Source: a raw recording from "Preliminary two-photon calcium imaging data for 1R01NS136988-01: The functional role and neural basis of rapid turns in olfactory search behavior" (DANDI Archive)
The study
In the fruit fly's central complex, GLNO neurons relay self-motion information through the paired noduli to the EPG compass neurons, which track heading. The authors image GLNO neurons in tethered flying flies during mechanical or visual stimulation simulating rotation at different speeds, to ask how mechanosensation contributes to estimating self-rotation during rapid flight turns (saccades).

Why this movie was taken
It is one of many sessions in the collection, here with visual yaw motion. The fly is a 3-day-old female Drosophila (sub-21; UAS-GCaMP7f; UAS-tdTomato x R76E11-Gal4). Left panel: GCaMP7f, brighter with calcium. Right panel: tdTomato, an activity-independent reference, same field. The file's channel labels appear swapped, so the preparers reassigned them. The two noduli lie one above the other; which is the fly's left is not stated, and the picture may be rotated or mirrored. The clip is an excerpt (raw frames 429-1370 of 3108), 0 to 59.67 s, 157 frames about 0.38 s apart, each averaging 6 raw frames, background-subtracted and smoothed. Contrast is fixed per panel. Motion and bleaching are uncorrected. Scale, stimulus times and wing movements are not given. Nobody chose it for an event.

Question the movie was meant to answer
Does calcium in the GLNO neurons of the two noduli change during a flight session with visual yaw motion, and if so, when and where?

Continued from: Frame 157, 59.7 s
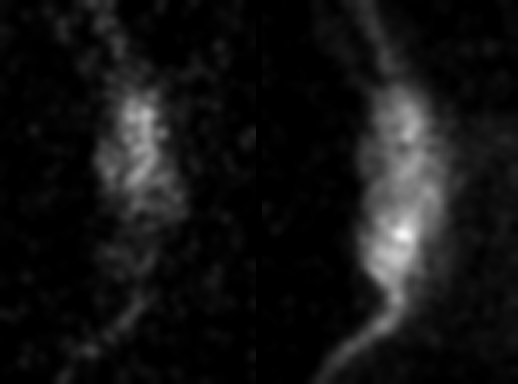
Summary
GLNO neurons carry self-motion signals from the gall and lateral accessory lobe into the paired noduli (PMC6283239). In other work, they contact PEN neurons there (PMC9477501), which shift the EPG heading signal. Here, GLNO calcium repeatedly changed sides. The lower nodulus led at 0 s, and the upper first took over by 6.5 s. Exchanges then recurred at irregular intervals with no clear period, some within a second (31.4 to 33.7 s). The lower terminals led in about two thirds of the frames, with paired surges (13.0 and 15.3 s; 24.5 and 26.4 s) and a plateau of nearly 4 s from 34.8 s. The upper terminals burst most strongly at 8.8, 23.0, 34.0 and 42.5 s and during the last 4 s. The lower surges looked brighter, but tdTomato is also stronger there; each side varied about fourfold, so both probably respond about equally. Both sides were weak at times, as at 14.9 and 54.3 s. Alternating sides would suit a turn-direction signal, with each side probably following its own drive. Fast falls fit reduced spiking plus calcium clearance and sensor decay; longer plateaus probably need continued spiking.

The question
The movie answers this partly. GLNO calcium clearly changes, mostly in opposite directions in the two noduli (correlation about -0.8). The lower side dominates at 0, 7.3, 32.5, 45.9, 50.1 and 53.2 s; the upper leads at 6.5, 8.8, 23.0, 39.8, 42.5, 49.0, 55.5 and 59.7 s. At 18.7 s they are nearly even. tdTomato changes by only about a quarter, without overall loss, so movement or bleaching cannot explain the reversals. Its small changes rise and fall with GCaMP7f on each side, probably from slight sensor light in the reference channel, tissue movement, or both. The same opposition appears in another session of this fly, in a second fly with visual yaw, and in a third with mechanosensory stimulation, so it is not special to this clip. PEN calcium in walking flies flips between the noduli as the fly turns (PMC5440168), which makes a turn signal plausible. The movie cannot show whether visual yaw, attempted turns or internal activity drives the changes, nor which direction each side prefers, because stimulus times, wing movements and anatomical side are missing.

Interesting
1. GLNO activity can collapse on one side without the other rising (1.5 and 14.9 s), and an upper rise can coexist with lower activity (52.8 s). This suggests separate, graded drives more than strict mutual inhibition. I am moderately sure, because residual sensor signal can inflate overlap. Silencing one side while imaging the other would test it.

2. The lower neurite follows its terminals with a delay of about 0.4 s: it stays bright after they fade (39.4, 44.8 s) and has barely brightened at the start of some surges (24.1, 34.8 s). Slower calcium build-up and clearance in the axon could explain this. My confidence is moderate, because the delay recurs in two other visual sessions, though it is only one frame long. Faster imaging during controlled GLNO stimulation would test it.

3. The upper terminals usually respond somewhat more toward the end far from the lower nodulus, but the bias varies within one episode, from about 1.4-fold at 42.1 s to near even at 42.5 s, while the overall signal barely changes. Differently tuned cells may occupy different zones. My confidence is low, because noise, labelling and focus could contribute. Single-cell labelling with graded yaw speeds and motion correction would test it.

